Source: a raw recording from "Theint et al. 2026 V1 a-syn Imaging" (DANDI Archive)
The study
Lewy body dementias involve alpha-synuclein aggregates in cortical neurons and impaired visual perception. The authors injected primary visual cortex (V1) of Thy1-jRGECO1a mice with alpha-synuclein pre-formed fibrils, which seed aggregates, or a control solution, and imaged the awake mice through a cranial window over the following months.

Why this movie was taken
It is one of many recordings of spontaneous or grating-evoked activity, not chosen for what it shows; it may be uneventful. Mouse 122, awake and head-fixed, faces a black screen 8 months after injection; which injection it got is not stated. Two-photon imaging, upper layers of V1, 70 µm deep. Left: fluorescence of jRGECO1a, a red calcium indicator that brightens in neurons and their processes when they fire; it does not report aggregates. Right: rise above each pixel's 30th percentile (dF/F), black 0% to white +60%; faint flickering grain is photon noise. Each panel is about 370 pixels wide, 1.1 µm per pixel. The clip is 59.6 s from a longer 10 Hz recording, four raw frames averaged per frame (0.4 s), so brief events are blurred. Frames were aligned and smoothed; motion in depth and bleaching are uncorrected. No stimulus times apply.

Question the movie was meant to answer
What spontaneous calcium activity, if any, occurs in this field, where and when?

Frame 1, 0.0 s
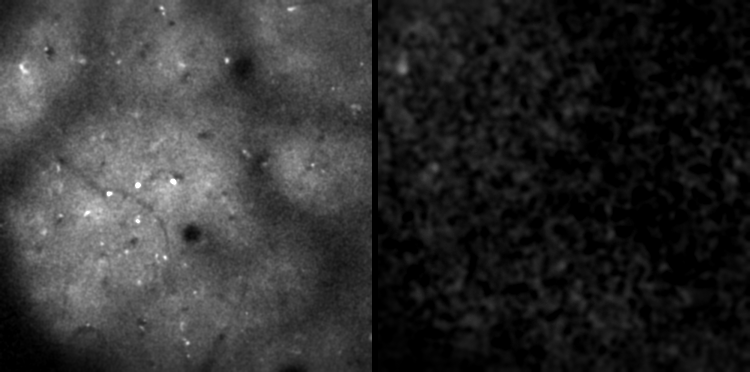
At 70 µm below the surface, this field probably lies in layer 1 of V1, where pyramidal neurons of deeper layers send their apical tufts and meet long-range and local axons. That fits the frame: jRGECO1a gives a fine, continuous haze of neuropil with no clear cell bodies. Vessels interrupt the neuropil. The broad dim bands are probably shadows of pial vessels overhead, the round dark holes are probably vessels descending through the plane, and the thin curved dark line is probably a capillary.

When a dendrite or axon fires, calcium enters through voltage-gated channels, and through NMDA receptors at active synapses, and the indicator brightens. In Thy1-jRGECO1a mice it also fades fast: in V1 cell bodies under light anaesthesia the signal halves in about 0.11-0.18 s [PMC6181368], so most of a brief transient can be gone within one 0.4 s frame. The recording asks whether these processes fire spontaneously, months after an injection that could have seeded alpha-synuclein aggregates.

For now the network is nearly quiet, raised by only about 4%, with a focal rise of about 30% at a bright hooked process near the upper left edge, possibly the tail of an earlier transient. The compact bright puncta may be indicator in lysosomes, where jRGECO1a is known to accumulate [PMC4846379], or cross-cut processes. The brightest few are saturated in this display, so their apparent steadiness says nothing about whether they are active.

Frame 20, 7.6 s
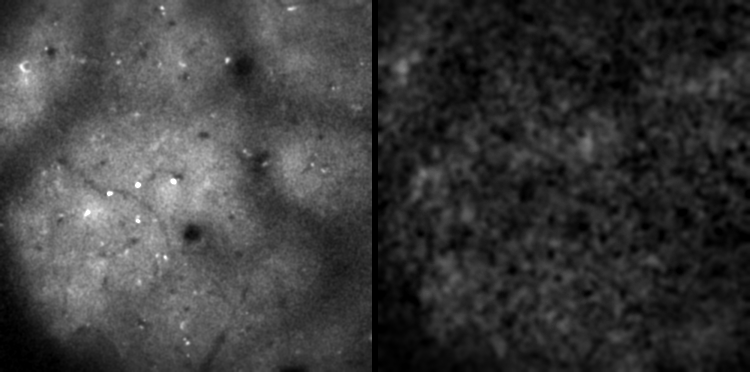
The neuropil is quiet for most of these seconds but already moves as a population. A shared rise of about 6-7% at 2.8-3.2 s is over by 3.6 s, a weaker one of about 4% follows at 4.8-5.2 s, and by 7.6 s the whole field is climbing again, to about 9% from 5% one frame earlier. Opposite ends of the field rise together, as expected if many axons and apical tufts, too fine to resolve, receive shared input. V1 neuropil is known to fluctuate coherently over at least 200 µm [PMC5519560]. Arousal or locomotion could drive this, but that is a guess, since behaviour is not shown.

Single elements also act on their own. A small structure at the lower right edge jumps to about 30% above its surroundings at 0.8 s, falls to about 17% at 1.2 s and is nearly gone by 1.6 s, the course of a brief calcium transient in a dendrite or bouton. A punctum to the right of the upper-left process is raised by nearly 20% from 2.8 to 4.0 s. The upper-left process brightens at 2.4-3.2 s and again at 7.6 s, when it looks more ring-like, so a small depth shift may contribute there.

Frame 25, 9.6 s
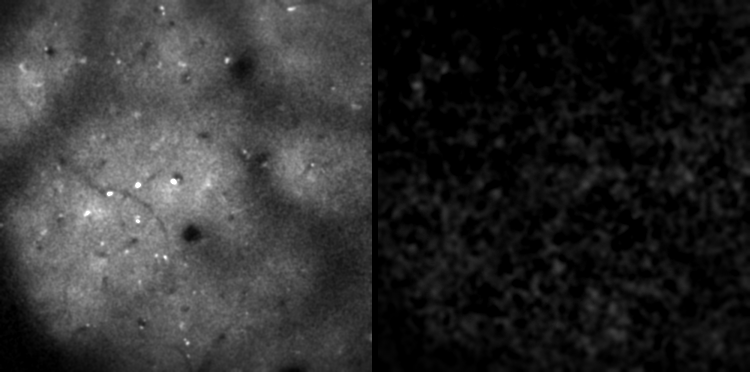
The neuropil's shared rise peaks at about 13% at 8.0 s, falls by half within one frame, lingers at 6-8% until 9.2 s and is almost gone by 9.6 s. At the peak dF/F is raised in every part of the field; the lingering phase at 8.8-9.2 s is strongest along the bottom of the field, at about 10-12%. A volley in many axons and tufts, then a weaker second one, would give this course, with calcium pumped out between them and jRGECO1a releasing it quickly. The halving within 0.4 s is not too fast for the indicator in these mice [PMC6181368].

The brightest part of the peak, a band from the left side toward the upper centre, is less secure. It follows the border of a vessel shadow, where a small sideways or depth shift would also brighten the tissue, so movement may add to it. A compact structure at the capillary's left end and the upper-left process also brighten, to about 48% and 39%, and fade by 8.8 s with the wave. They could be dendrites or boutons taking part in it, although their outlines change slightly.

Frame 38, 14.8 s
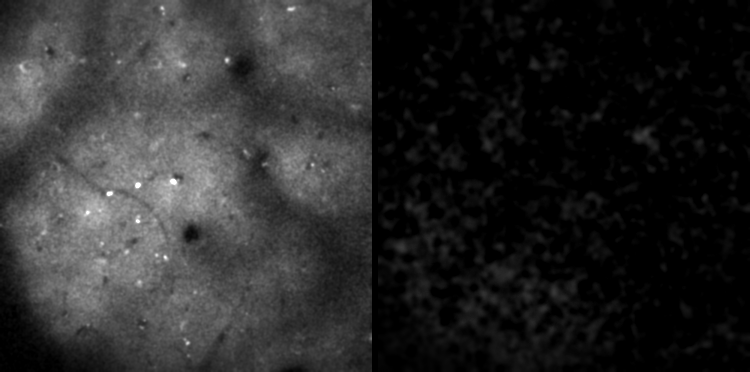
The neuropil stays low as a population, with ripples of only about 4-5%, while a few small elements brighten one after another. The upper-left process rises at 11.2 s, peaks near 33% at 11.6 s and is down by 12.8 s. A structure near the lower right edge then rises over 12.0-12.4 s to about a third above its surroundings, drops to about 12% at 12.8 s and is almost gone by 13.2 s. The punctum right of the upper-left process climbs from 12.4 s to a peak near 30% at 12.8 s and fades in place over the next second. Last, a ring with a dim centre, roughly 15 µm across in the smoothed signal, lights up in the upper centre at 14.0 s, strengthens at 14.4 s and nearly vanishes by 14.8 s.

A rise over a frame or two followed by a graded fade in place is what local calcium entry should look like, and the surrounding tissue is not recruited. The compact ones could be boutons, spines or cross-cut dendrites. The ring is the size of a small cell body with an indicator-free nucleus, or a process looping round something dark; nothing here decides which. Their order does not show a signal travelling between them, as nothing visible links them.

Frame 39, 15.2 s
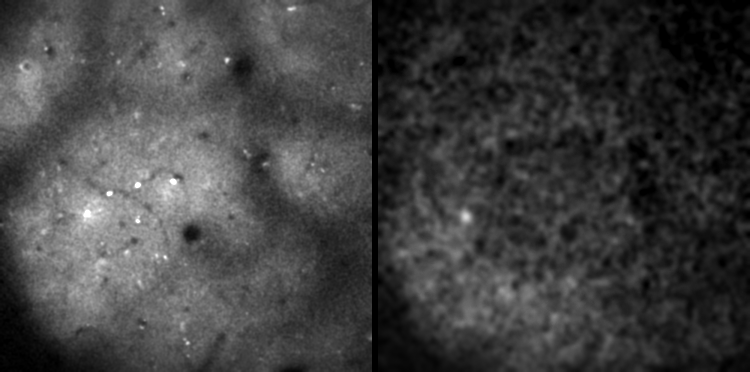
The neuropil brightens again within one 0.4 s frame, by about 11% overall, from about 20% at lower left to 4% at upper right. The descending vessel left of centre stays dark in dF/F, so the rise belongs to the tissue around it. A shared volley reaching many axons and tufts could produce this, perhaps with a change in arousal or movement, which the recording does not show. The small inert puncta scattered through the tissue keep their own brightness while the haze between them rises, so the illumination did not simply increase.

One bright punctum left of centre gains a soft halo, about 40% above its baseline. A local calcium transient in a bouton or dendrite is possible. But the thin capillary is slightly fainter and the upper-left process turns ring-like, so the plane has probably also shifted a little, enough to change such compact structures. A small shift explains a broad rise less easily, since neuropil is much alike a few micrometres up or down. The most likely reading is shared activity accompanied by a small movement.

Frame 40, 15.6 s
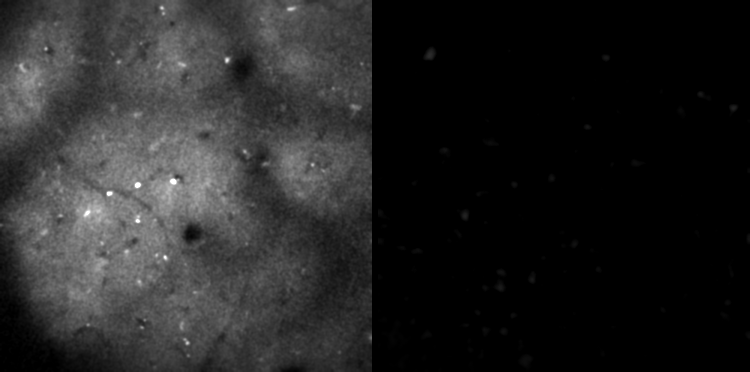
The neuropil's surge is over within one 0.4 s frame, which fits a short shared volley as well as it fits movement. With a half-decay of 0.11-0.18 s in these mice [PMC6181368], jRGECO1a loses most of its signal between two of these frames once firing stops. The field ends about 7% below its reference level. That level is only the lower third of this clip's own values, so falling beneath it means less ongoing activity than usual rather than anything abnormal. Only faint scattered spots stay visible, including one near the upper-left process.

The anatomy settles at the same moment: the capillary regains its usual contrast, the upper-left process loses its ring, and the punctum left of centre shrinks to a small elongated one. A small return in depth therefore probably happened and may explain the punctum. The inert puncta elsewhere keep their usual brightness through the drop, so neither dimmer illumination nor a large loss of focus explains the fall of the neuropil. Movement and arousal often accompany V1 activity, so both may have occurred together.

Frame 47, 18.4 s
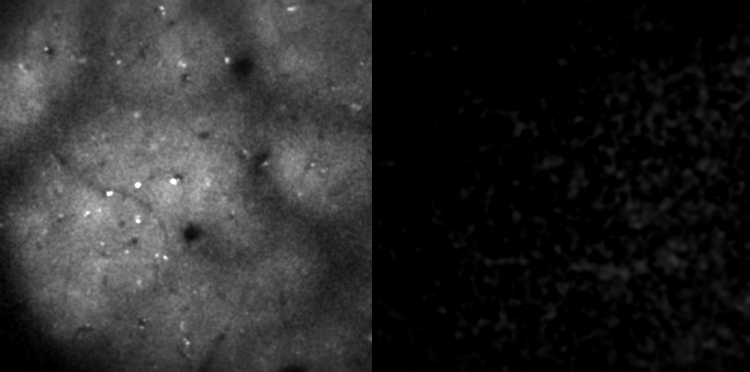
The neuropil stays below its usual level for most of this interval, with one brief partial recovery. After about -6% at 16.0 s, dF/F climbs by some 8 points to about 2% at 16.4-16.8 s, slightly higher on the right, then falls back to about -6% by 17.2 s. The capillary keeps its contrast throughout. A short, weak shared input to axons and tufts, lasting about two frames, would fit, and the quick fall is within reach of jRGECO1a in these mice.

The level then creeps up again, to about -1% at 18.4 s, with the right side near baseline and the left still several percent below it. The gradient could mean that axons and tufts on the right regain ordinary activity first, or that the brain is slightly tilted; its smoothness across the field does not separate these. The right side is recovering rather than strongly active. Horizontal streaks at 18.4 s probably come from brief movement during the scan. Scattered spots at 16.0 s stand out mainly because the tissue around them is so low.

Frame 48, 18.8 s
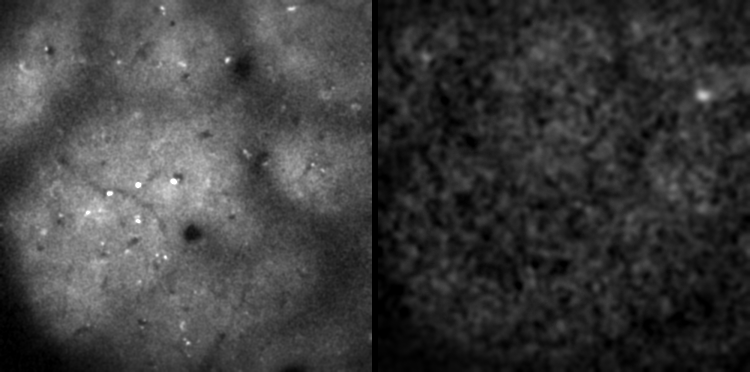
The neuropil now brightens almost everywhere, by about 10% within one frame, and the gradient of 18.4 s gives way to a more even lift of 8-13%, still slightly higher on the right. Shared input to many axons and tufts could produce such a rise, and the capillary stays continuous. The descending vessel left of centre keeps its width of about 21 µm and the inert puncta hold their brightness, so the rise is not a change in illumination. Some fine structure does differ from the frame before, so a small shift of the plane may accompany it.

The strongest change is focal. A small structure near the upper right edge, hardly visible before, rises to about 56%, some 35% above its surroundings, and shows a faint ring-like shape. At roughly 10-15 µm in the smoothed dF/F, it appears larger than a single bouton; it could be a dendrite firing locally or the edge of a cell body. It could equally have just moved into focus. Its appearance together with the field-wide rise would suit either.

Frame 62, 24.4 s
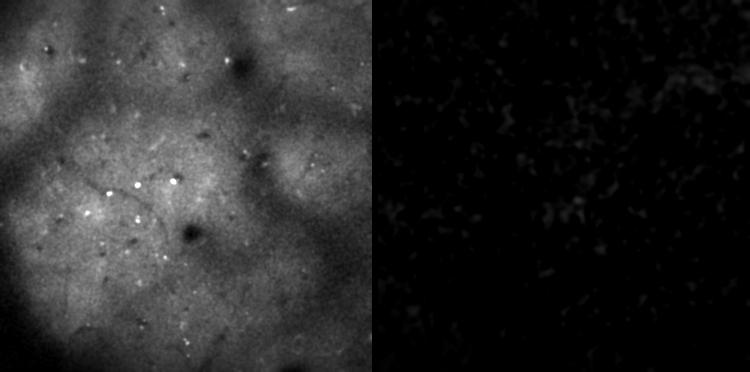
The neuropil holds its longest elevation so far, near 10% until 20.4 s, then weakens in steps to about 4%. It rises once more to 10% at 23.2 s and declines over three frames to -2% at 24.4 s. Lasting well over a second, this needs repeated input to axons and tufts, as during an aroused period; the mouse's behaviour is not shown. At 22.4-22.8 s the right side drops to 1-3% while the left stays at 5-9%, so the input may differ between regions, or the brain may tilt slightly. Slow changes in fine structure around 20 s also point to some drift in depth.

Near the upper right edge, the structure seen at 18.8 s is gone by 19.2 s, and a second one appears about 10 µm away at 20.0 s. It stands some 25-30% above its surroundings until 20.8 s, halves by 21.2 s and fades out by 22.0 s. That slow fade in place suits calcium in one process better than a quick pass through focus, although drift remains possible. A spot right of centre stays raised over a similar period, from 20.4 to 22.0 s.

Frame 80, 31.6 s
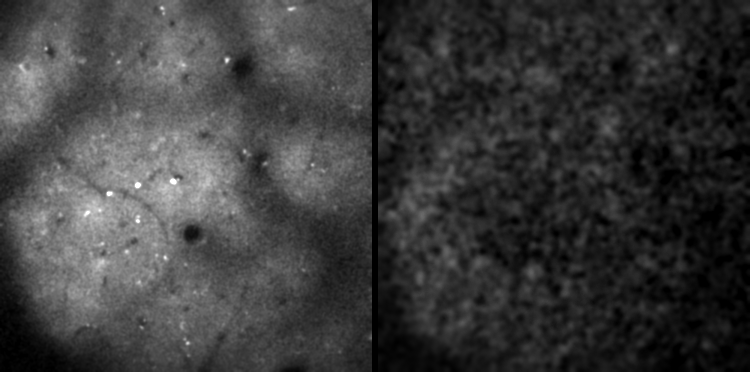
The neuropil is at its lowest here but far from still. It plunges to -13% for a single frame at 25.6 s, recovers, jumps from -6% to +7% at 27.2 s, with the right third at about 12%, and falls to -11% by 28.0 s. These are among the largest swings yet, and the capillary, vessels and puncta hardly change across them. That makes movement an unlikely cause and a shared change in axon and tuft activity the best one: a brief right-weighted volley inside a lull in ongoing input, cleared within a frame as jRGECO1a allows in these mice [PMC6181368].

From 28.4 s the level hovers near baseline, then rises in separate pulses: about 6% at 30.0 s, back to -2% at 30.8 s, and up again to 9% at 31.6 s, strongest along the left side at 10-13%. The descending vessel keeps its width throughout. Two compact spots light up separately while the tissue is quiet, one at the lower edge at 28.8 s for a single frame and one in the lower centre at 30.8 s, about 23% above its surroundings and weaker at 31.2 s. Boutons or dendrites firing alone would fit, though brief shifts in focus could imitate them.

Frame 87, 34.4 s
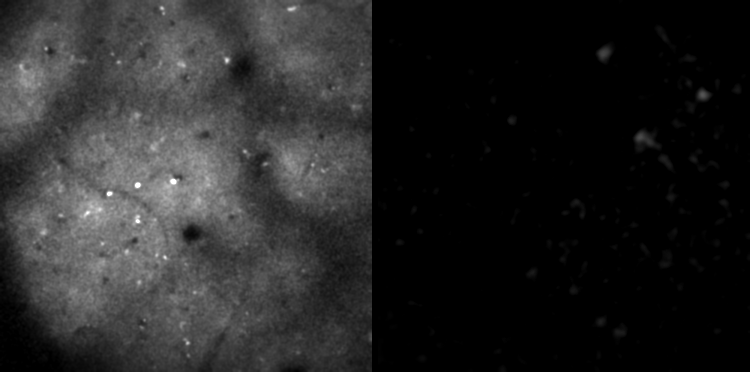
The neuropil halves its rise by 32.0 s, to about 5%, then pulses twice more, to 8% at 32.8 s and 9% at 33.6 s with a dip between, before falling to -5% at 34.4 s. Repeated short volleys in axons and tufts would give this pulsed course, since jRGECO1a in these mice can clear most of its signal between frames.

Within it, one thin process above the capillary lights up at 32.8 s along about 50 µm and is no longer distinct at 33.2 s. Its elongated shape, with the capillary still continuous, makes it a reasonable candidate for a firing dendrite or axon, although a process briefly entering the plane remains possible. At 33.6 s a compact spot near the bottom edge rises about 23% above its surroundings for one frame.

At 34.0 s elongated processes brighten beside the vessel right of centre and near the lower right, and part of the first persists at 34.4 s. The fine structure changes clearly at that frame, so a depth shift probably brings the remaining right-sided spots into focus. The inert puncta keep their brightness, so the shift was small, and the fall of the neuropil may still be mostly a pause in shared input.

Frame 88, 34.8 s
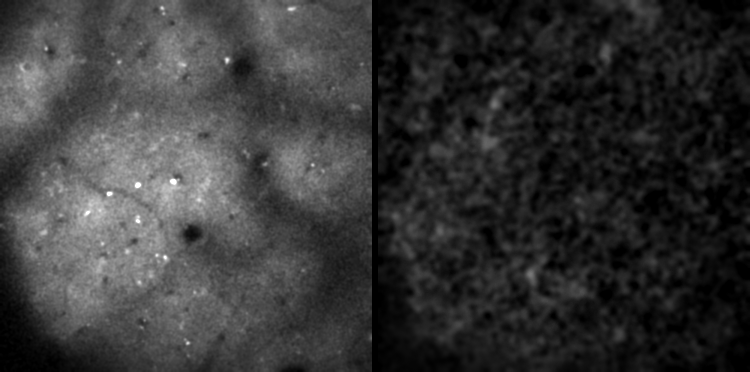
The neuropil returns from -5% to about 7% within one 0.4 s frame, slightly higher on the left. Axons and tufts resuming shared activity after a brief pause would do this, and the inert puncta keep their brightness across the change. A small depth shift is probably present as well: the capillary is fainter than at any earlier moment, the process beside the vessel right of centre fades, and most of the right-sided spots of 34.4 s disappear or weaken. The two cannot be fully separated here, but a shift small enough to leave the puncta unchanged is unlikely to account for a rise across the whole field.

One small spot in the lower centre, already faint at 34.4 s, brightens in the same place to roughly 27%, about 16% above its surroundings, and one in the upper right persists from the frame before. Because both span high and low states of the tissue, they are somewhat better candidates for local calcium entry into a bouton or dendrite, though two frames do not settle it. Two weak spots also appear above the capillary, roughly 50 µm apart. They could be parts of one process, but no continuous dendrite or axon links them clearly.

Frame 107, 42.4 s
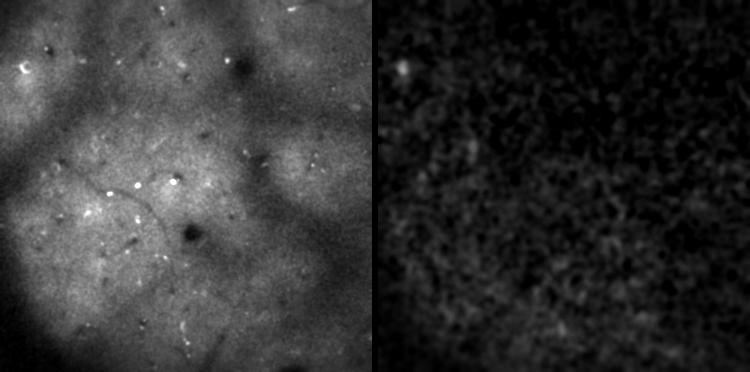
The neuropil carries its most gradual decline so far: a shared rise reaches about 11% at 35.6 s and steps down through 9% and 7% to 4% by 36.8 s. It then holds near 5% until 38.8 s before sinking to baseline by 40.4 s. Since jRGECO1a clears faster than this in these mice, the slow course suggests input to axons and tufts that tapers rather than stops. At 38.4 s the left side is at 5-10% and the right near 1%; unequal regional input or slight tilt could both do this.

At 35.6 s a compact spot in the upper centre rises about 27% above its surroundings and is not distinct at 36.0 s, as a local transient would be. Other structures move more slowly. A spot above the capillary strengthens from 38.4 s, peaks at 39.2-39.6 s and ebbs, while another at the left edge follows a similar course. Their shared, slow timing makes drift in focus at least as likely as firing.

The upper-left process rises abruptly at 41.6 s, reaches about 47% at 42.0 s and is still near 36% at 42.4 s. A short branch below it lights up at the same moments, as when a dendrite fires, though the hook's clearer outline keeps focus in play.

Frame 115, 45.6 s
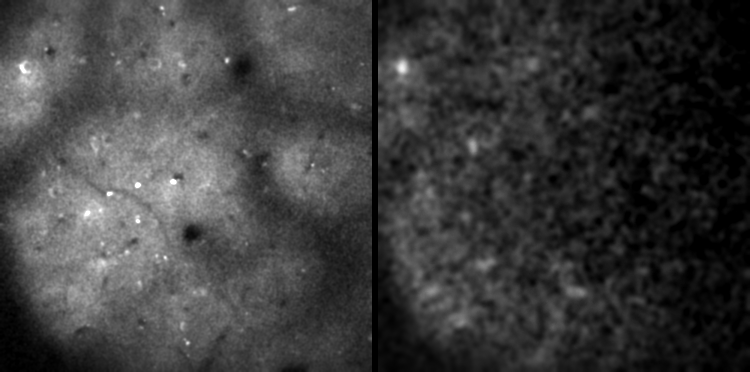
The neuropil idles at about 2-4% until 44.4 s, dips to -2% at 44.8 s, then climbs over two frames to about 10% at 45.6 s, left-weighted, with 14% on the left against 6% on the right. Growing shared input to many axons and tufts, stronger on one side, would fit. The inert puncta and the capillary change little, but several small spots appear together at lower left and in the lower and upper centre. They may be individual processes joining in, or parts of a slightly shifted or tilted plane.

The upper-left process stays raised throughout, close to 45-50% from 43.2 to 44.4 s. It then loses about half of its excess over the surroundings in one frame at 44.8 s and partly recovers by 45.6 s. Repeated firing could sustain this, and the quick halving is what jRGECO1a would show if firing paused. Its outline also varies between compact, tailed and hooked, so focus probably contributes. The spot above the capillary strengthens at 43.6 s, is lost by 44.8 s and returns at 45.6 s, which weakens the idea of steady drift into focus; intermittent calcium entry or back-and-forth movement remain possible.

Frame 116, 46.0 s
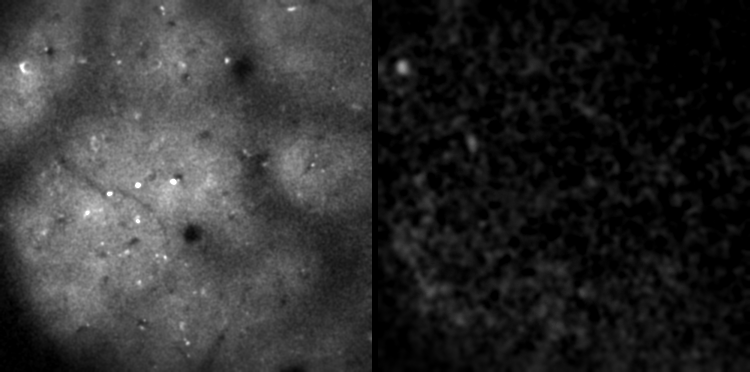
The neuropil loses most of its shared rise within one 0.4 s frame, from about 10% to 3%, as it would when a short volley in axons and tufts ends and jRGECO1a unbinds. The inert puncta hold their brightness and the capillary returns to its average contrast after a slight dimming. A small return of the plane may therefore accompany the drop and explain why the compact outlines at lower left fade with it. A trace of about 4% remains on the left, where the rise was strongest.

Two small structures outlast the drop. The upper-left process stays near 35% and the spot above the capillary remains raised in place at about 22%. The process keeps its full excess over the surrounding tissue, so it does not simply ride on the neuropil. Persisting across the change makes local calcium in a dendrite or bouton somewhat more plausible, though the upper-left process also becomes a thinner hook, so focus may still contribute.

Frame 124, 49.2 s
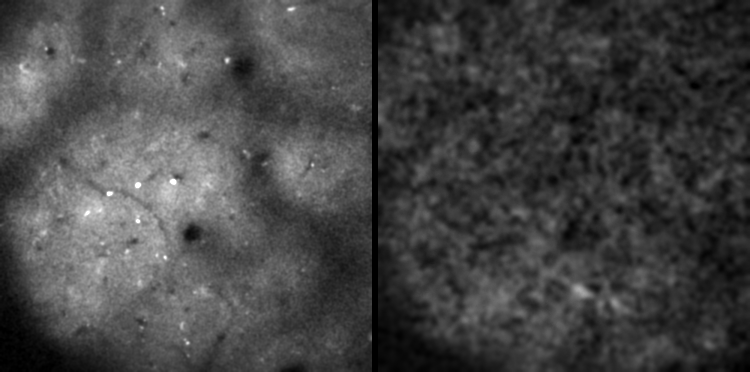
The neuropil falls below its usual level, stirs briefly and then makes one of the steepest rises of the minute so far. From 46.8 to 47.6 s dF/F sits at -1 to -3%. A weak lift to 2% at 48.0 s is lost again by 48.4 s, at -5%, and over the next two frames the field climbs to about 13%, reaching 16-17% along the bottom. A strong volley in many axons and apical tufts, recruited over roughly 0.8 s, fits this well. Every region takes part and the inert puncta hold their brightness.

A small structure in the lower centre is a good local candidate: it emerges at 48.8 s and is elongated at 49.2 s, at about 40%, nearly 20% above its surroundings. Two other fragments, one nearby and one near the upper left, brighten with it. Short dendrites or axons accumulating calcium within the volley would fit, as would processes coming into focus.

The upper-left process fades gradually from 46.4 s and is back at its surroundings by 47.2 s, while the tissue around it is also falling. It returns in a stretched form at 48.0 s and is lost by 48.4 s. Its changing shape leaves open how much of this is firing.

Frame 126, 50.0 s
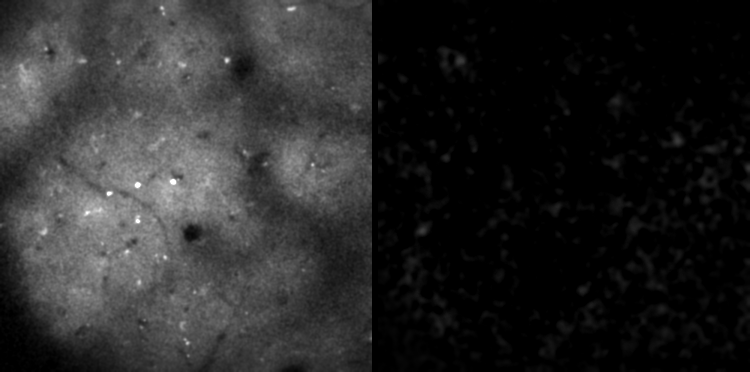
The neuropil loses its shared rise in two steps, about half by 49.6 s and the rest by 50.0 s, when it sits just below its usual level. Both steps are within reach of jRGECO1a in these mice, whose signal halves in 0.11-0.18 s [PMC6181368], so the volley that peaked at 49.2 s seems to taper and then stop. The inert puncta hold their brightness. Some fine structure changes at 50.0 s, so a small shift of the plane may add to the last step.

The small lower-centre structure remains a good local candidate. It stays in place, keeps its excess at 49.6 s while the surrounding tissue halves, shrinks from elongated to compact, and drops to under half by 50.0 s. That lag fits calcium in a bouton or short dendrite. Its neighbouring fragment is already lost by 49.6 s, however, so focus may contribute. Two spots near the upper left, one about 26% and the other about 20% above their surroundings at 49.6 s, are nearly gone at 50.0 s, leaving a faint ring-like patch. They could be a brief transient along one process or a momentary change of plane.

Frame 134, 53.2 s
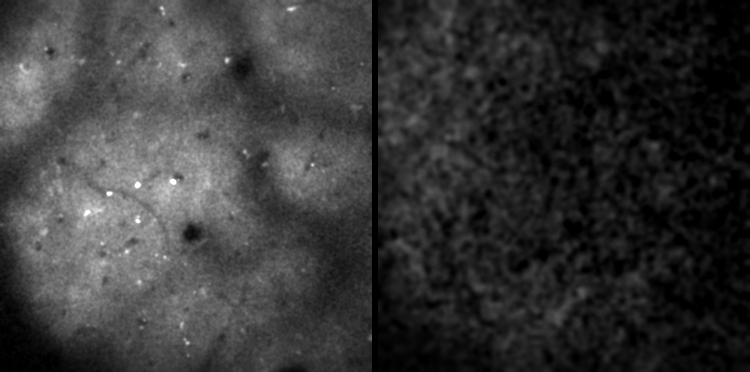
The neuropil shows regional rather than shared activity here. After staying near baseline to 51.2 s, the left half drops to about -6% at 51.6 s while the right stays level. The right side then climbs smoothly over four frames, from 0 to nearly 8% at 52.8 s, while the left lags near 2%. At 53.2 s the balance reverses, with about 9% on the left and 4% on the right. Different axons and tufts recruited in turn could produce this, and jRGECO1a clears fast enough in these mice for each side to rise and fall separately. Slight brain tilt could give a similar seesaw, so the regional reading is only moderately secure; the slow right-sided climb is its best support.

The upper-left process rises to about 27% at 51.2 s, some 18% above its surroundings, and fades over the next two frames to about 8% and then 3%. Measured against the neighbouring tissue this is a graded decline in place, as a local calcium transient would give. A spot near the lower edge brightens with it for one frame. The lower-centre structure is faintly raised again at 53.2 s but barely exceeds its surroundings.

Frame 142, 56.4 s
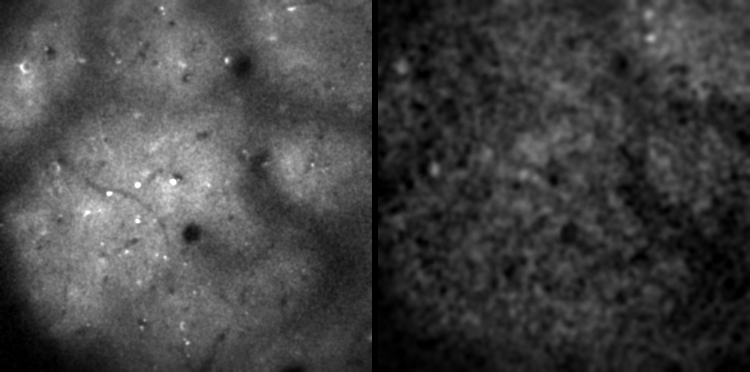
The neuropil now fires in repeated shared volleys. A left-weighted rise to about 12% at 53.6 s steps down through 7% at 54.0 s to 1% at 54.4 s. A second, of about 8% at 55.2-55.6 s, is gone by 56.0 s, and a third reaches 12-13% at 56.4 s, strongest in the upper right at about 19%. The stepped fall of the first and the quick fall of the second are both open to jRGECO1a in these mice, and the inert puncta hold their brightness throughout.

Two small structures give the clearest local transients yet. At 55.2 s one in the upper centre and one beside the descending vessel, about 240 µm apart, rise together to about 46% from nothing visible. Relative to their surroundings they fade in parallel, from about 30% to 20%, 10% and then zero by 56.4 s. The neuropil does not follow their course, so they are not simply riding on it. Boutons or dendrites of co-active neurons would fit; the upper one has a ring-like outline about 13 µm across. A short streak right of the upper-left process outlasts them at 56.0 s.

At 56.4 s fine structure changes and two spots appear in the upper right, so a small depth shift probably accompanies that last rise.

